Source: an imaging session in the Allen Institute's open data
# VIP interneurons whose picture preferences build over seconds

When the picture on the screen changed, this mouse could report it with a lick in under half a second. The VIP interneurons in her visual cortex took several seconds to settle on the new picture. Nearly all of them distinguished among the eight pictures she was shown, and they kept their preferences for an hour. Yet those preferences were faint on the first flash of a new picture and grew as it repeated.

The same cells barely noticed a short walk but climbed through a long one. Drinking a reward quietened them for about five seconds. They were most active when the pictures stopped altogether. In this animal, a flash could suppress VIP cells within a fifth of a second, but their overall level reflected the last several seconds.

## The circuit and the experiment

VIP cells, named for the vasoactive intestinal peptide they contain, are a small class of inhibitory neurons concentrated in the upper cortex. Other work has shown that they mainly inhibit somatostatin interneurons, which inhibit the dendrites of excitatory pyramidal cells and also inhibit VIP cells in return. Active VIP cells can therefore release pyramidal cells from inhibition. Locomotion and arousal recruit them, and their sensory tuning is usually described as weak.

This session from the Allen Institute followed 25 VIP cells in one six-month-old female mouse, using the calcium indicator GCaMP6f. Ten lay in primary visual cortex (V1), 158 µm deep. Fifteen lay in the neighbouring lateromedial area (LM), at 144 and 215 µm. One bright LM cell appeared at both depths and is counted once. "Activity" below means fluorescence as a percentage above a cell's resting brightness, which includes background light. "Firing" is inferred from sharp calcium rises and probably misses isolated spikes.

For an hour, a natural picture flashed for 250 ms every 750 ms, with grey in between. After a series of at least ten flashes it changed, and a prompt lick earned water. On 157 occasions a flash was left out. Five minutes of grey came before and after the task, and a short film ended the session. The mouse had learned the task with other pictures but had seen these eight in seven earlier sessions.

She had a habit of taking a few steps on her wheel, licking, stopping and starting again, roughly every four to five seconds. Premature licks, which postponed the change, cut short 521 of 744 trials. She caught 54 of 59 changes in the first half hour, helped by guessing: she also licked on 6 of 10 test trials with no change. In the second half hour, when she licked less, she caught 40 of 134.

## Each picture sets its own average level of activity

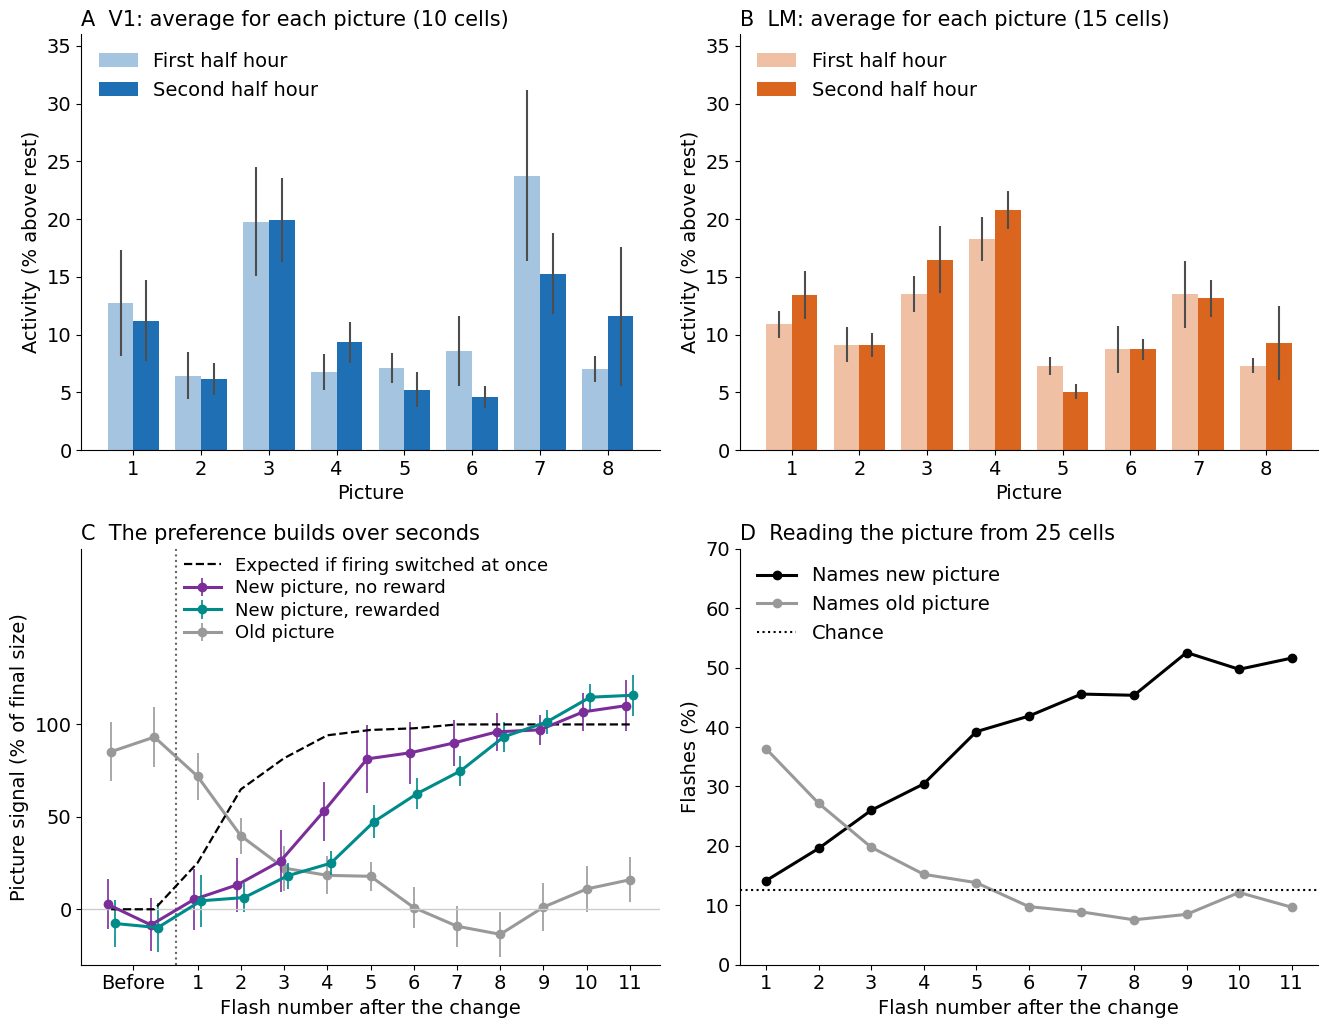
Once a picture had been repeating for a few seconds, the VIP population fluctuated around a level characteristic of that picture (panels A and B; error bars and bands in all figures are standard errors). In both areas that level ran from about 6% for the least effective picture to about 20% for the most effective. Across 199 series, 24 of the 25 cells distinguished the pictures better than shuffled labels allowed. Seventeen did so in their sparser inferred firing.

The preferences were broad and lasting. A typical cell's best picture, chosen in one half hour, gave three times the activity of its worst in the other half hour. Its profile over the eight pictures correlated at 0.80 between halves, although only 11 cells kept exactly the same favourite. Patterns from one half identified the picture in about 64% of the other half's series, where chance is 12.5%.

The V1 cells largely agreed with each other: all ten favoured picture 3 or picture 7, and their profiles correlated at 0.82. LM cells agreed less, at 0.47. As a group they favoured picture 4, which did little for V1.

Behaviour does not account for this. Walking speed differed slightly between pictures, but speed and pupil size together identified the picture only 15% of the time. Twenty-one cells stayed selective after allowing for recent walking, pupil, gaze, licking, reward, brain movement and time in the session. The surrounding tissue varied with the picture only a tenth as much as the cells did.

A likely explanation is that each VIP cell pools input from many neighbours, so its level reflects how a picture engages that patch of cortex. The V1 and LM patches may simply have been viewing different parts of the pictures.

## The preference builds over several flashes

After a change, the sustained pattern belonging to the new picture was barely present on the first two flashes. It reached 18% of its final size on the third flash, 38% on the fourth and 63% on the fifth, three seconds after the change. By the eighth it was at 95%. Drinking lengthened the delay but did not create it (panel C). The signal reached half its size on about the fourth flash when no reward came, and on the fifth or sixth after a reward. After unrewarded changes, activity rose from 12% to 22% over repeats of a favoured picture and sank from 12% to 7% over repeats of a disfavoured one.

The old picture's signal faded sooner, falling to 40% by the second flash. On the first flash, the population pattern still pointed to the old picture 36% of the time and to the new one only 14% of the time (panel D). By the seventh flash it named the new picture 46% of the time.

The old picture's trace need not be a memory, because it faded just as lingering calcium would. The new picture's delay is too long for that explanation. If calcium signals add up simply, the decay of these cells' own responses to omitted flashes predicts that an immediate switch in firing would be more than half expressed by the second flash (dashed line in panel C). Even without a reward, the real signal trailed this by about two flashes. Inferred firing also rose late.

The cells were not blind to the first flash. When picture 7 appeared, V1 activity rose by an average of 7 percentage points within 0.4 s, and a readout fitted specifically to first flashes named the picture 23% of the time. But the mouse's rewarded licks came at a median of 0.46 s, so the larger, slow signal cannot have guided them.

There is a precedent. During ten seconds of high-contrast stimulation, VIP cells in V1 grow more responsive while many other neurons fade (Heintz and colleagues, 2022). Here a similar growth accumulated across separate flashes, survived the grey gaps and depended on the picture. One guess is that a new picture first recruits strong inhibition onto VIP cells, perhaps from somatostatin cells. As that inhibition adapts, it would uncover differences between pictures. A slowly growing input from higher areas, tied to expecting the next change, could also contribute.

## LM cells fire in the gaps, while V1 cells barely keep time

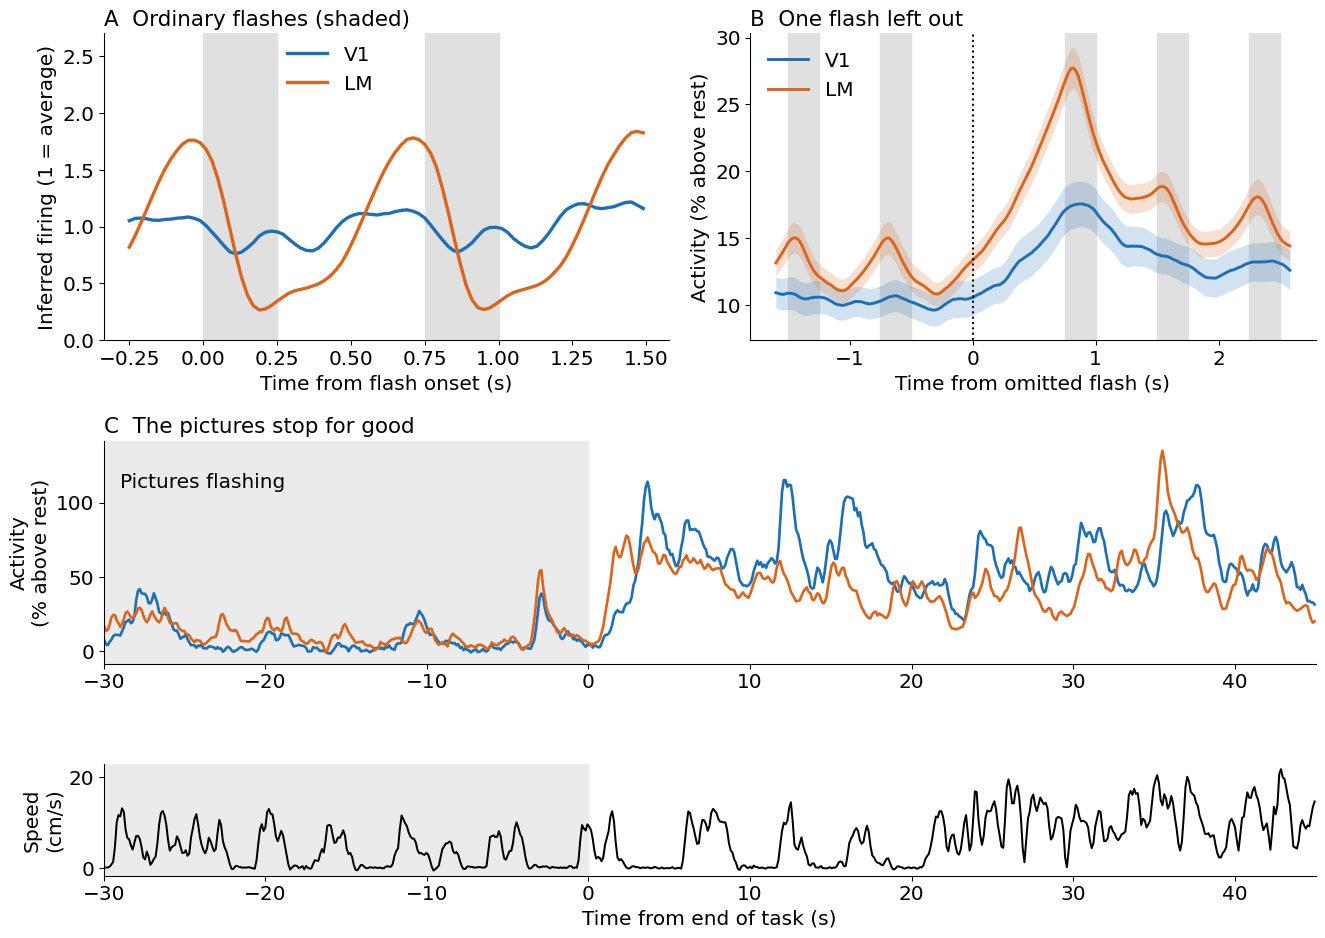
LM cells fired mainly when the screen was blank (panel A). Their firing climbed through each grey interval, peaked as the next flash arrived and fell by about 85% within 0.2 s. All eight pictures suppressed them in this way. Their preference among pictures was largely a matter of how strongly they fired in the grey between flashes.

The median LM cell fired 3.8 times as much at the end of the gap as just after flash onset. In V1 the ratio was only 1.4. Part of the reason is that two pictures briefly excited the V1 group while several others suppressed it, so the effects cancelled.

When a flash was omitted, the climb continued until the next picture cut it off (panel B). Twenty-two of the 25 cells responded. Activity rose by 12 percentage points in LM and 6 in V1, although individual cells in the two areas overlapped widely. The LM population's rise stood clear of ordinary fluctuations on 48% of omissions, and the V1 population's on 16%. The LM rise was similar whether the mouse walked or stood still. Between the first twenty minutes and the last it grew from 8 points to 14, and the V1 rise from 1 to 8. The cause is unclear, since over the same hour her performance declined, her pupil widened and the focus drifted.

Ramping in the gaps is the known behaviour of VIP cells with familiar pictures, whereas novel pictures drive them directly (Garrett and colleagues, 2020). This suggests that, after seven sessions, LM was treating this second picture set as familiar. The simplest mechanism is inhibition that arrives with each flash and then wears off.

## Ending the pictures releases every cell

The end of the task was, in effect, an omission that never finished (panel C). All 25 cells became more active, LM first and V1 a second or two later. Mean activity went from 9% in the last 20 seconds of the task to 56% between 2 and 20 seconds afterwards. No equally long stretch of the task matched it, although one reached 50%.

The mouse's behaviour had not yet changed. She averaged 3.2 cm/s before and 3.1 cm/s after, and her pupil stayed the same size. Only after about 20 seconds did she begin to walk continuously, and her pupil then widened sharply. Over the full five minutes of grey, activity averaged 39%, against 11% during the task. At matched walking speeds it was still more than twice as high.

The grey before the task points the same way. Activity then was only 16%, but the mouse was mostly still, and it rose when the pictures and her walking began together. In the half minute or so that she spent moving at 3 to 10 cm/s on that first grey screen, activity was 28%. At the same speeds it was 31% on the grey after the task, but only 12% during the task and 13% during the film.

The picture stream therefore seems to hold VIP cells far below their available range. This fits the finding that most high-contrast stimuli suppress them (Millman and colleagues, 2020). A "favoured" picture may often be the one that suppresses them least, and an omission response may be the first second of a much longer release. The opening surge, seen only once, exceeded the usual level on grey. It may include a rebound from an hour of suppression, or surprise that the task had ended.

## V1 cells burst as a group

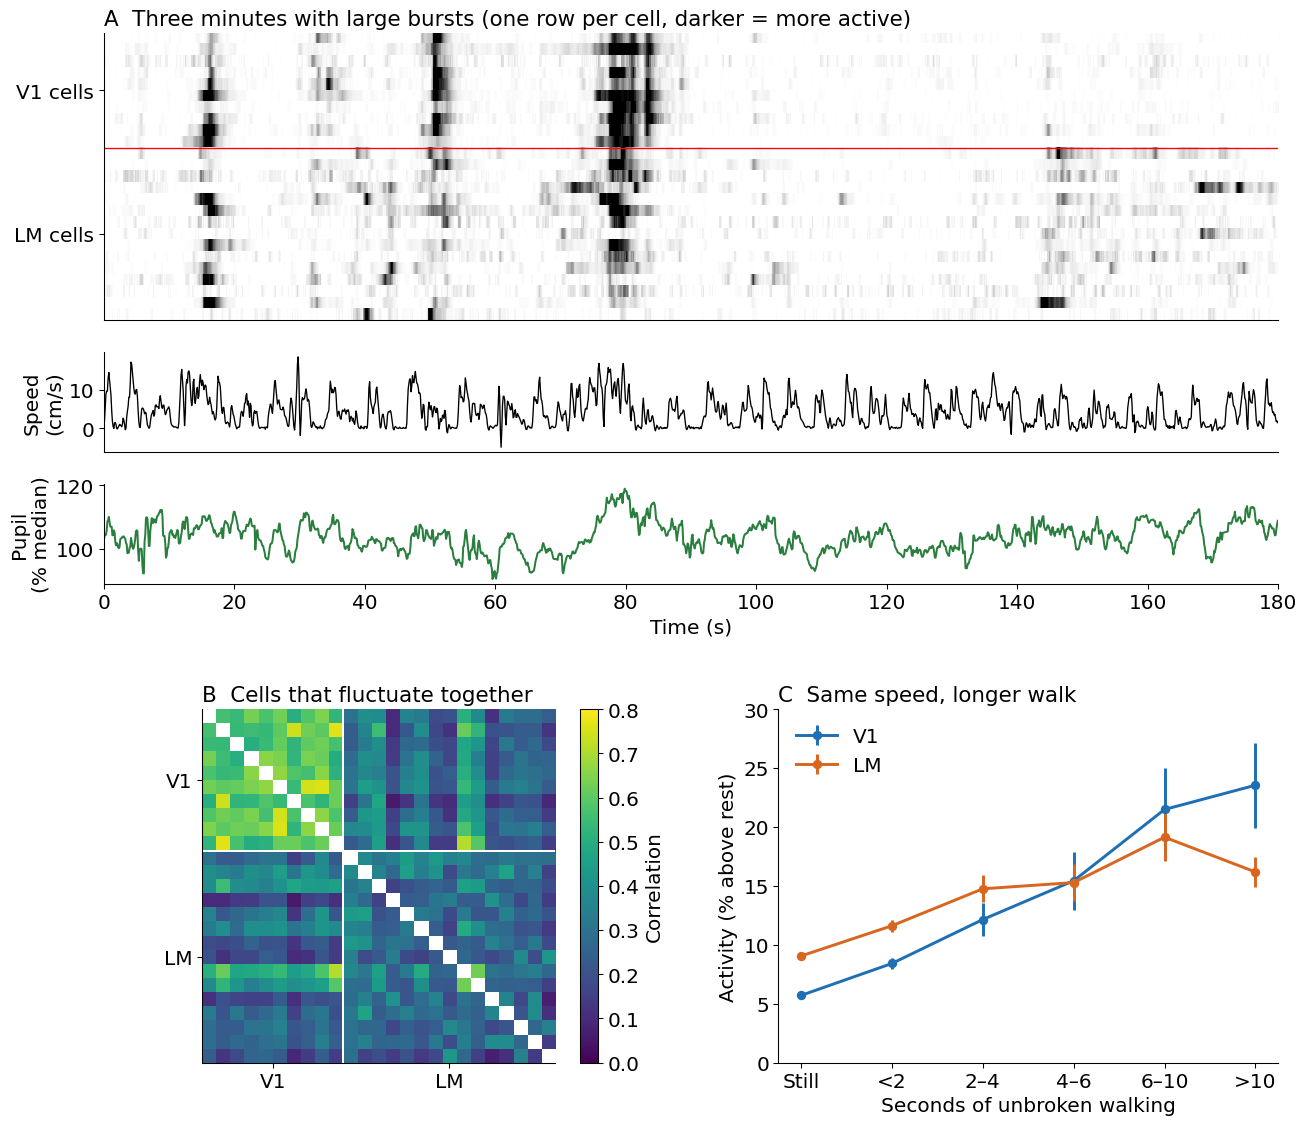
Most of the time these cells were quiet. The median cell produced 3.6 detectable calcium events per minute, with a range from 0.3 to 17. In V1, the quiet was broken by collective bursts (panel A). The group's mean activity, typically 5%, peaked above 40% in 59 separate bursts during the hour. A typical burst lasted 2.8 s and involved eight of the ten V1 cells and six of the fifteen LM cells. The 5% of the time that V1 spent above this level held 61% of its inferred firing. Only 11 bursts followed an omission.

Pairs of V1 cells correlated at 0.60 on average, against 0.28 for LM pairs (panel B). An LM cell resembled a V1 cell, at 0.29, as much as it resembled its own neighbours. Within V1, distance made no evident difference: two cells at opposite edges of the field correlated at 0.76.

The contrast between areas held among the brightest cells and on the grey screen. It also remained, at 0.50 against 0.23, after allowing for pictures, omissions, licking, reward, walking, pupil and brain movement. It was not absolute. Three LM cells followed the V1 group closely, and during the film, when the mouse sometimes sprinted, the gap narrowed to 0.58 against 0.49.

Both areas probably receive a common signal about brain state, which dominates this V1 patch and competes with more individual inputs in LM. Local amplification could turn that signal into bursts. Some VIP cells release acetylcholine onto other VIP cells (Granger and colleagues, 2020), and any VIP cell that silences a somatostatin cell may free its neighbours. This recording cannot separate shared input from such mutual recruitment.

## A long walk counts for more than a short one

VIP cells are well known for responding to locomotion, yet this mouse's habitual starts hardly moved them. Across 258 brief walks, peaking at about 10 cm/s, activity rose by only about 2 percentage points in either area.

Duration mattered (panel C). Comparing moments when her speed was near 7 cm/s, V1 activity was 8% in the first two seconds of a walk and 21% after six to ten seconds. LM rose less, from 12% to 19%. The growth occurred within individual walks: across 85 long ones, average V1 activity doubled between the opening seconds and the sixth second while speed stayed about the same.

Walking over the preceding several seconds predicted 27% of the variance in V1 population activity, less if the task's first ten minutes are left out, but only 7% in LM. Picture identity showed the reverse order, predicting 4% in V1 and 12% in LM. Most of the variance in both areas remained unexplained.

The pupil widened as walks lengthened, and during V1 bursts it was about 7% wider than ten seconds earlier. The cells may therefore follow a slowly building arousal that a few routine steps do not produce. Acetylcholine is a plausible carrier, since cholinergic axons in cortex stay active during the long dilations that accompany locomotion (Reimer and colleagues, 2016). It was not measured here.

## Drinking quietens the population

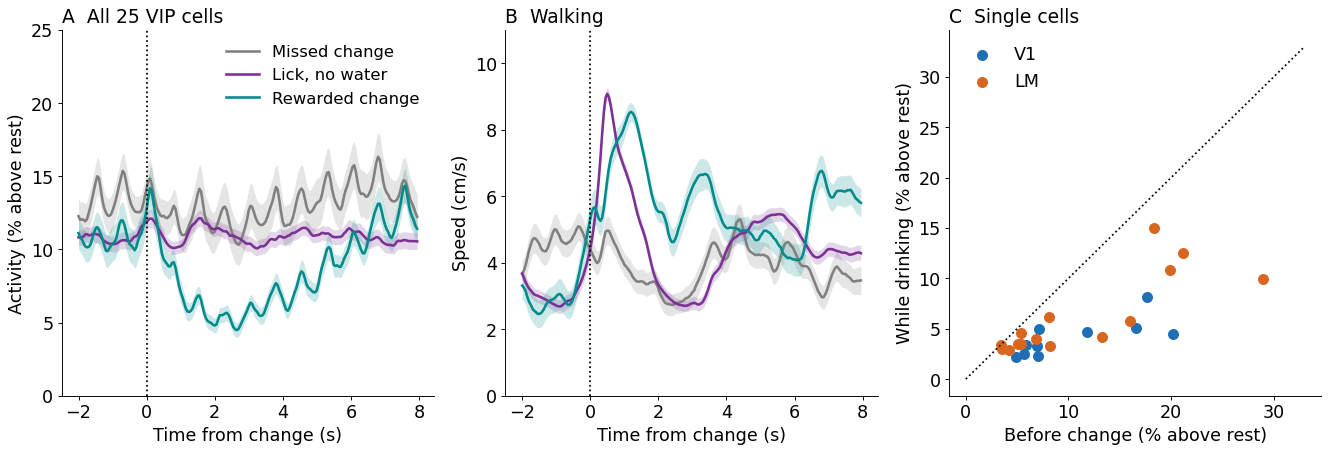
After the 94 correctly reported changes, mean activity halved, from 10.9% to 5.3%, and inferred firing fell by about 80% (panel A). Activity was lowest about 2.4 s after the change and recovered by about six seconds. All 25 cells declined on average (panel C), and 24 fell reliably below their usual level. None of the 59 V1 bursts peaked between half a second and four seconds after a reward, where five or six would be expected by chance.

The usual explanations predict the opposite. The mouse's speed doubled as she drank (panel B), and her pupil widened slightly. Missed changes brought a shallower dip, from 13.5% to 11.8% on average, or from 10% to 6% in the median. But she slowed down after misses, which could account for that dip and not for the one after rewards. Brief unrewarded licks, aligned in the figure to the same moment of licking, came with a similar lunge forward and produced no lasting dip. A shift in focus is also unlikely: cells that brightened as the focus drifted during the session were suppressed about as much as cells that dimmed.

This contrasts with a report that reward activates most VIP cells across the cortex, including V1, in mice first learning an auditory task (Szadai and colleagues, 2022). The stage of learning may matter, since water presumably taught this experienced mouse little. One guess is that consuming an expected reward briefly withdraws the drive that otherwise builds while she walks and watches. Prolonged licking may play a part, as 31 long bouts without water brought a smaller decline, from 11.4% to 9.4%.

## What this suggests about the circuit

These are 25 cells from one mouse, with one patch of each area. The differences between V1 and LM could belong to those patches, or to the VIP subtypes that happened to be visible. Neither somatostatin nor pyramidal cells were recorded, so the effects on them are inferred from known wiring.

Within those limits, the cells worked on two timescales. A fast process, clearest in LM, shut them down with each flash and let them recover in each gap. Slower processes, lasting two to ten seconds, shifted their overall level according to which picture had been repeating, how long the mouse had been walking and whether she had just drunk. If these cells disinhibit pyramidal neurons as VIP cells do elsewhere, that relief would be weakest just after a reward. It would be strongest after a favoured picture had repeated for several seconds, late in a long walk, or when the screen went blank.

